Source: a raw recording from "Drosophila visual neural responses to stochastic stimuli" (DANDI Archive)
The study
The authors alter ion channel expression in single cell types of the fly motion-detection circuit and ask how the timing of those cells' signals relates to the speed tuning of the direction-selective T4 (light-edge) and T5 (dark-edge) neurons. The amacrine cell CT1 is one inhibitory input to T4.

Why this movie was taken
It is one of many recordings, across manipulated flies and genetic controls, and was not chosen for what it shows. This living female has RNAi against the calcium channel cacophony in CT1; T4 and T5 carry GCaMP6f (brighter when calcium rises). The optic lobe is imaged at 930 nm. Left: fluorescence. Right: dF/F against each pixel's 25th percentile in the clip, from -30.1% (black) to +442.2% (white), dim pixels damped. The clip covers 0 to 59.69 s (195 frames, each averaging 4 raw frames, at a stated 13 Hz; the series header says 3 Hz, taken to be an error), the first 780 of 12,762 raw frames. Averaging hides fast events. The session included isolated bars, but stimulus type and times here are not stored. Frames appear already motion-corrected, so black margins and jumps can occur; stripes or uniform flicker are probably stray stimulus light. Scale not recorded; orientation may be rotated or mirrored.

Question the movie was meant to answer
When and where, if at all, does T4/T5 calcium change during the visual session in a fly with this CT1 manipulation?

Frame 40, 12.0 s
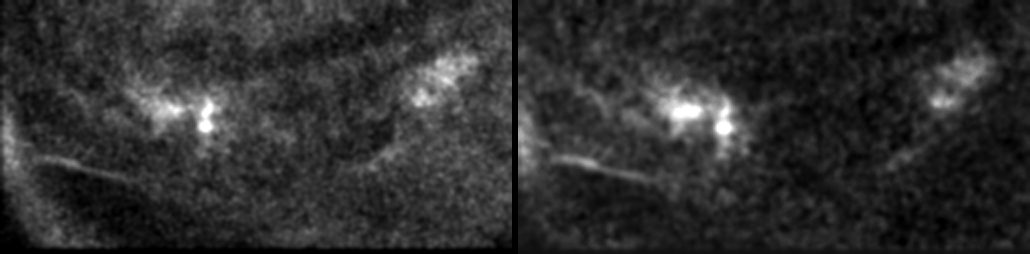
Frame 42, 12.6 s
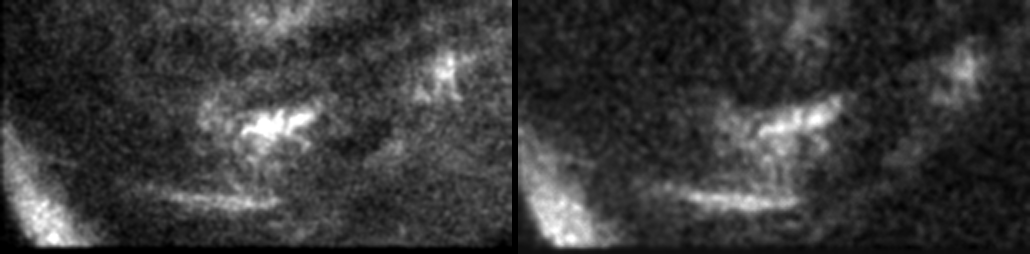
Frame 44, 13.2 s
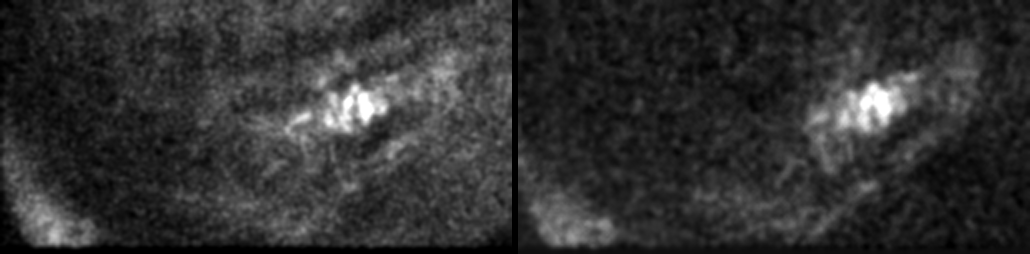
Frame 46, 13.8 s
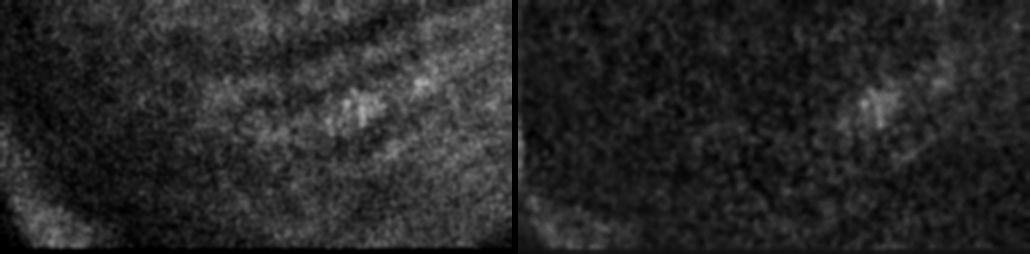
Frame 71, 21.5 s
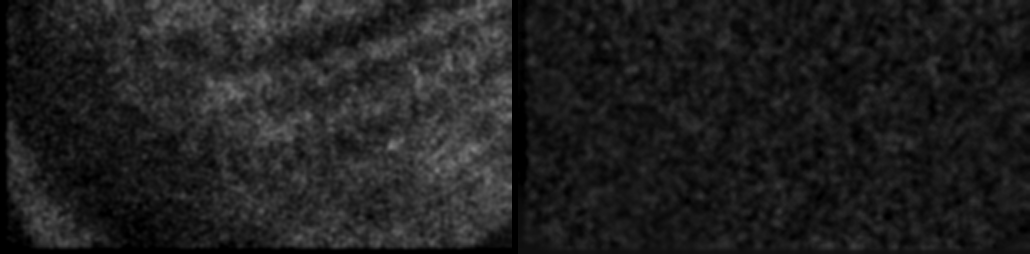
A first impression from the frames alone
Rim and corner take turns across four bouts, as a light/dark by two-direction stimulus set would produce. Seen: the rim is strong in the first and third sweeps and near rest in the second and fourth, when the corner patch rises with curved strands. Sweep direction is away, away, toward, toward. Established: T4 dendrites (light edges) lie in the medulla and T5 dendrites (dark edges) in the lobula. Inference: the four bouts may be light-away, dark-away, light-toward and dark-toward, so the calcium itself may reveal the missing stimulus order and separate T4 from T5 in flies where both carry the same indicator. In one control fly the rim also rose weakly in the second and fourth bouts, so the separation may not be absolute.

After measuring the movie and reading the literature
Light and dark edges light different fly regions
In all six fly recordings one edge of the visual brain lit up more in the first and third moving-stimulus bouts, apparently brightening ones, than in the second and fourth, while an opposite region preferring the other two bouts was found in only two flies.

T4 and T5 cells both send axons to the lobula plate, but T4 collects input in the proximal medulla and T5 in the lobula. Where both carry the same indicator, activity in the two input regions should tell light-edge from dark-edge motion. The first reader proposed that this movie shows that. What decides it most directly, a stimulus log or single-type lines, is not available, and the corner half does not repeat in most flies.

Seen in this fly. The rim rises by +2.68 and +1.89 dF/F in bouts 1 and 3 and by +0.16 and +0.11 in bouts 2 and 4, against noise of 0.047. All seven rim slices agree, and background subtraction leaves the index at 0.95. The corner does the opposite: 0.22, 0.88, 0.09, 1.07. The wave moves away from the rim twice, then toward it twice, and the dominant layer band switches with it. In a held-out test, 20 of 25 blocks preferring bout 2 over bout 1 also preferred bout 4 over bout 3, against 121 of all 420. The turn-taking is not strict: the corner also rises outside the sweeps, and the fibres respond in every bout.

Seen in other flies. The rim order holds in 6 of 6. A region preferring bouts 2 and 4 appears in 2 of 6, and the polarity map repeats significantly in 3 of 6. In two flies the rim also responds in bouts 2 and 4, partly perhaps through movement.

Inferred. A diffuse pedestal is higher after bouts 1 and 3 than in the other intervals, in 24 of 24 comparisons across six flies. In the main movie one step is almost independent of pixel brightness, as stray screen light would be; other steps and flies depart from that, so out-of-focus calcium could contribute. Light, dark, light, dark, with direction changing after bout 2, is the simplest reading. Anatomy fits: T4 fibres run to medulla layer 10, T5 fibres to lobula layer 1, and T4 prefers light, T5 dark edges. Identity of rim and corner remains untested. Averaging four frames blurs timing but cannot make opposite regional preferences; the short clip holds only two bouts of each kind.

Novelty. Sorting T4 from T5 with moving light and dark edges is routine, nearest in PMC8769539, also checks. The source paper could not be opened. Controls show the same rim order, so nothing here is attributable to CT1 RNAi. What remains is a probable stimulus order for these files: useful annotation, ordinary biology.

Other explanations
(1) Stray stimulus light alone makes the rim look selective: about 3%. In the main movie the pedestal is about 30 raw units against rim peaks of 624 and 435, and the index stays 0.95 after subtraction.
(2) The pedestal is out-of-focus tonic calcium, not screen light: about 15%. Against additive light: slopes on baseline reach 0.289 and -0.184, one intercept is -25.3 (rec_15983122), and the main L1-d1 slope is 0.171. It decays slowly in places. For light: 24 of 24 signs and similar steps within each fly. If this rival holds, the rim still alternates but the polarity is no longer independently supported.
(3) Bouts differ in another property (speed, bar or edge, screen region): about 9%. The whole rim alternates (7 of 7 slices) and in the main movie layer bands respond at the same places in both members of a pair, but no stimulus record excludes it.
(4) Movement or focus: about 2% for the main movie. In rec_15982359 and rec_15982998 it may add to the weak bout-2 and bout-4 rim signal: borders shift by several pixels and in bout 2 the third nearest the border rises most (414/309/282; 300/141/93), though inner thirds also rise.
(5) Effect of CT1 RNAi: unsupported. Both controls and the Mi1-slo fly show the same rim order. The two flies with a bout-2/4 region are both CT1-RNAi (2 of 3 against 0 of 3), but this is too few and depends on the imaged plane.

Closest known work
Nearest: PMC8769539 (opened by passages). GCaMP6f in T4/T5 axon terminals; ON and OFF edges in four directions plus a contrast selectivity index separate T4 from T5 in a mixed recording. Same logic; there the stimulus is known and terminals are used, here the stimulus is inferred and input regions are used.
PMC7069908 (opened by passages): review of Maisak 2013; T4 prefers ON and T5 OFF edges in single-type lines, four directions in four layers.
PMC13211874 (opened by passages): T4/T5 recordings always start with ON and OFF edges in four directions for automated ROI selection.
PMC5582866 (opened by passages): ON and OFF edges for direction selectivity; T4 dendrites in proximal medulla, T5 in lobula.
PMC6797552 (opened by passages): T4 bundles to M10, T5 sheets to lobula layer 1; anatomy only.
PMC5047565 (opened by passages): lobula plate direction maps with gratings; no polarity.
Left as new: only the recovery of a probable unrecorded stimulus order in these archived files.

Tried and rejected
Blind factorisation gave components firing in bouts 1/3, 2/4, 1/2 or 3/4 but no clean polarity-by-direction split. The claim that rim and corner both repeat across flies was rejected: the bout-2/4 region is in 2 of 6; among blocks preferring bout 2 over bout 1, those also preferring bout 4 over bout 3 were 20 of 25 and 17 of 23 in the two positive flies, but 0 of 1, 0 of 0, 1 of 4 and 1 of 7 in the rest. A fixed lower-right square is no test of the corner in other flies, as orientation and framing differ. A CT1-RNAi effect was rejected for too few flies and hand-drawn rims. Fibres alone do not tell T4 from T5. PMC6748873 could not be opened.

